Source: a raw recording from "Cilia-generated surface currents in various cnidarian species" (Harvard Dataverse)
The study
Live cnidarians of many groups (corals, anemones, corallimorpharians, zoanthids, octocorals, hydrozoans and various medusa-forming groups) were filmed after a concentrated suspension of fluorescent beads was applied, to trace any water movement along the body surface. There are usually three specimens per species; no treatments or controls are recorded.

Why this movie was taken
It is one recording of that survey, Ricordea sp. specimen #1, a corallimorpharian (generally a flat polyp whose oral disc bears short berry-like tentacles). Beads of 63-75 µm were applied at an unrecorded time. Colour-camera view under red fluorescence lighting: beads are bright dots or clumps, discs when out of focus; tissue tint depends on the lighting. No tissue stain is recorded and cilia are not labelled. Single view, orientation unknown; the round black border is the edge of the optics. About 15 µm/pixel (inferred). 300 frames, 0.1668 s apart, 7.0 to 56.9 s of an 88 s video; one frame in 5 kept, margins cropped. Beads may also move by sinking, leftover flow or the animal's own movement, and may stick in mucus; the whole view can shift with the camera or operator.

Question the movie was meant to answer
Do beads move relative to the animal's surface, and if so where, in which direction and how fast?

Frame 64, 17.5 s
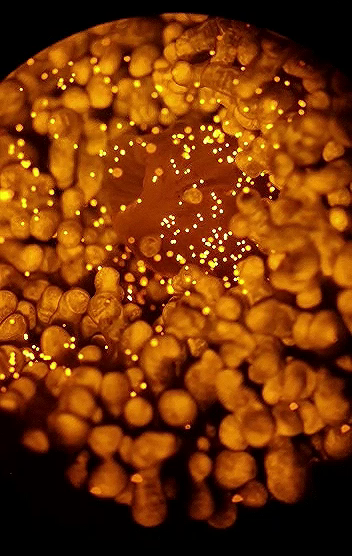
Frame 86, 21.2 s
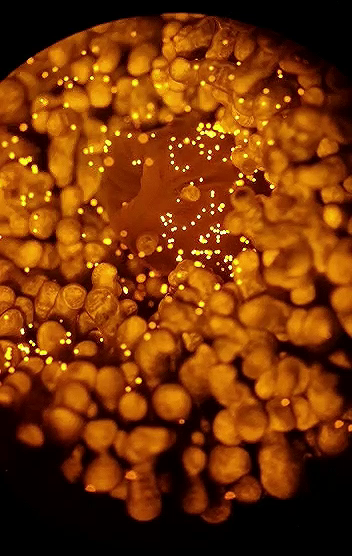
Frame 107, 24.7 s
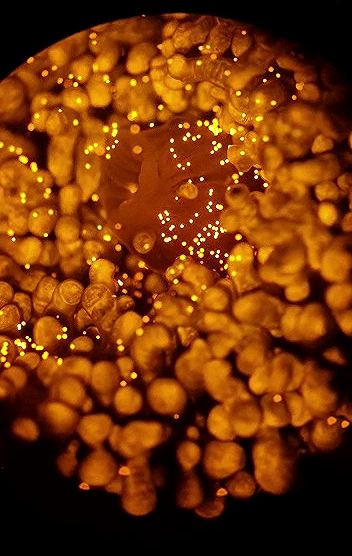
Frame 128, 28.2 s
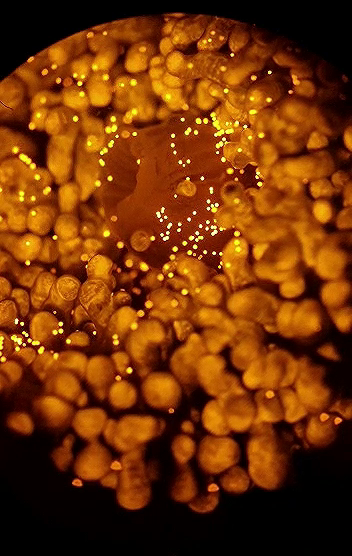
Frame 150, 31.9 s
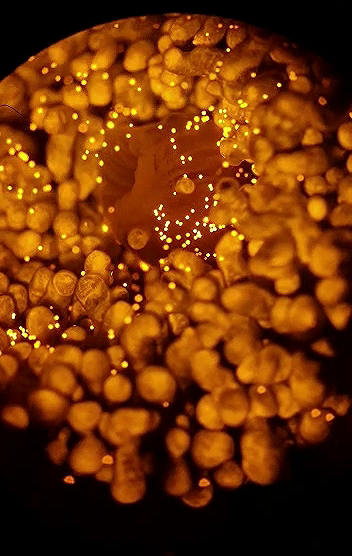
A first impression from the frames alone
Simultaneous intake and outflow of 63-75 µm beads under one lip-like fold. Seen: beads slip under the tip, side and base of the fold and glow through its thin tissue. Others emerge from under its side (about 14.5, 25.0, 26.3, 28.7, 40.4, 45 and 54.0 s), sometimes within a second of an entry, and some loop back. Tissue at the fold's edge moves far less than the beads. Known: anthozoan cilia can carry particles to the mouth, and black corals occasionally eject them [PMC13319206]; corallimorpharians generally have weak or no siphonoglyphs, so a sorted inflow groove is not expected. Inference: either an eddy turning under an overhang, or two-way exchange at a mouth lip. Both would repeatedly present particles at one place without committing to swallowing. The mouth itself is not seen.

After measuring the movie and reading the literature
Beads slip under a polyp's fold and reappear
Tiny beads drift under a thin fold on this coral-like polyp, and in at least five of twelve counted entries a bead came out beside the fold within about a second, which may be a small whirl of water, though no bead was followed while hidden.

What could not be tested comes first: no bead was followed while hidden, there is no side view, and no movie with stopped cilia. The one statistical link between entries and exits also fails when entries are found automatically (3 of 6, p = 0.20).

What is seen is solid. On the bare oral disc of this Ricordea polyp a pale fold overhangs a ribbed pocket. With the view stabilised and each frame from 46 inspected, beads go under the tip, side and base of the fold and some glow through it. At 7 of 7 times the first reader listed, a bead appears from its side. In 4 of 8 events tried, the bead is cut to a sliver by the edge, as expected if the fold hides it; exits 131, 201 and 229 show whole discs at once. The fold edge mostly creeps while beads reach about 0.7 mm/s.

How often do beads return? By eye I counted 12 entries; 7 are followed by an exit within a second, or 5 of the 9 surer ones, while 3 of these have no exit assigned and one waits 2 s. By the same non-blind tally, five of the reader's six later exits come 0.5-1.0 s after an entry (p = 0.007). Two measured pairs lie only 0.1-0.15 mm apart. I favour a small eddy under the overhang, at about 60%, returning some beads and losing or keeping others. Exchange with the pharynx, alone or mixed in, remains open.

Other recordings show related movement at a visible mouth. In specimen 3 beads surface from the slit about five times, which suits exchange as much as an eddy. In specimen 2 one bead circles about three times at the lip, near 0.8 s per turn, while the nearby disc stays still. The third recording could not be judged, and these may be one animal, so the claim covers this polyp's fold and no wider group.

The source paper (PMC13111671, read in part) reports star-shaped disc currents and groups Ricordea as mostly outward; I found no lip eddy in it. The nearest known result is in black corals: 0.25 mm ciliary vortices at the open mouth, outward flow and occasional ejection (PMC13319206). What is left as new is modest: a corallimorpharian case with counted under-fold events. Cilia as the driver, and the fold as a mouth lip, are inference. Full-rate tracking and a side view would decide it.

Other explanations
(1) TWO-WAY EXCHANGE WITH PHARYNX OR GUT, about 25%. FOR: at least 3 of 12 entries not returned; beads surface from the mouth slit about 5 times in specimen 3 and a dim bead brightens inside the slit in specimen 2 at 157-161. AGAINST: short waits and nearby exits when a return is seen. A mixture of both fits too.
(2) LEFTOVER FLOW OR SMALL TISSUE MOVEMENTS, about 10%. AGAINST: the edge mostly creeps. FOR: no control; in specimen 2 the mouth window containing the bead shifts up to 2.2 px and partly with it (correlation 0.49), perhaps the bead itself, against a 6.9 px orbit.
(3) PROJECTION: beads came from above, about 5%. FOR: exits 131, 201 and 229 appear as whole discs. AGAINST: slivers in 4 of 8 events and glow through tissue.
(4) THE FOLD IS ONLY A DISC CREASE away from the mouth: about 25%, overlapping with the eddy; it would remove the feeding meaning.

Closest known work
PMC13319206 (opened), black corals, nearest: same - 0.25 mm ciliary vortices at the open mouth, outward flow there, particles carried to the mouth and occasionally ejected. Left as new - a corallimorpharian, with beads going under a fold and event-by-event counts.
PMC13111671 (opened in part), source: same animal and beads, disc-wide currents; differs - no lip recirculation found.
PMC7200650 (abstract in search only), Porites lutea: ciliary vortices in the boundary layer.
PMC9467362 (abstract in search only): recirculation behind ridges, driven by outside flow.

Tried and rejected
AGAINST MY READING: automatic entries give no timing link (3 of 6 reader exits, p = 0.20; 2 of 5 automatic exits, p = 0.41), though the tracker misses two entries seen by eye and loses merging beads. Band velocities show no clean in and out lanes. The orbit's autocorrelation in specimen 2 is weak (0.23 at lag 6), so the period rests on about three visible turns of one bead. The over-the-top control in a check failed. Approach-and-leave counts do not show beads went inside. CORRECTED: my first version said beads usually come back and gave the drift as down the view; only 7 of 12 (5 of 9) are followed by an exit within 1 s, and drift was up and left.
COULD PROCESSING CAUSE IT? No averaging was used for the events. Single-view projection cannot make slivers or glow but could explain whole-disc exits. Keeping one frame in five (0.167 s) leaves the hidden path unsampled and could pair different beads.

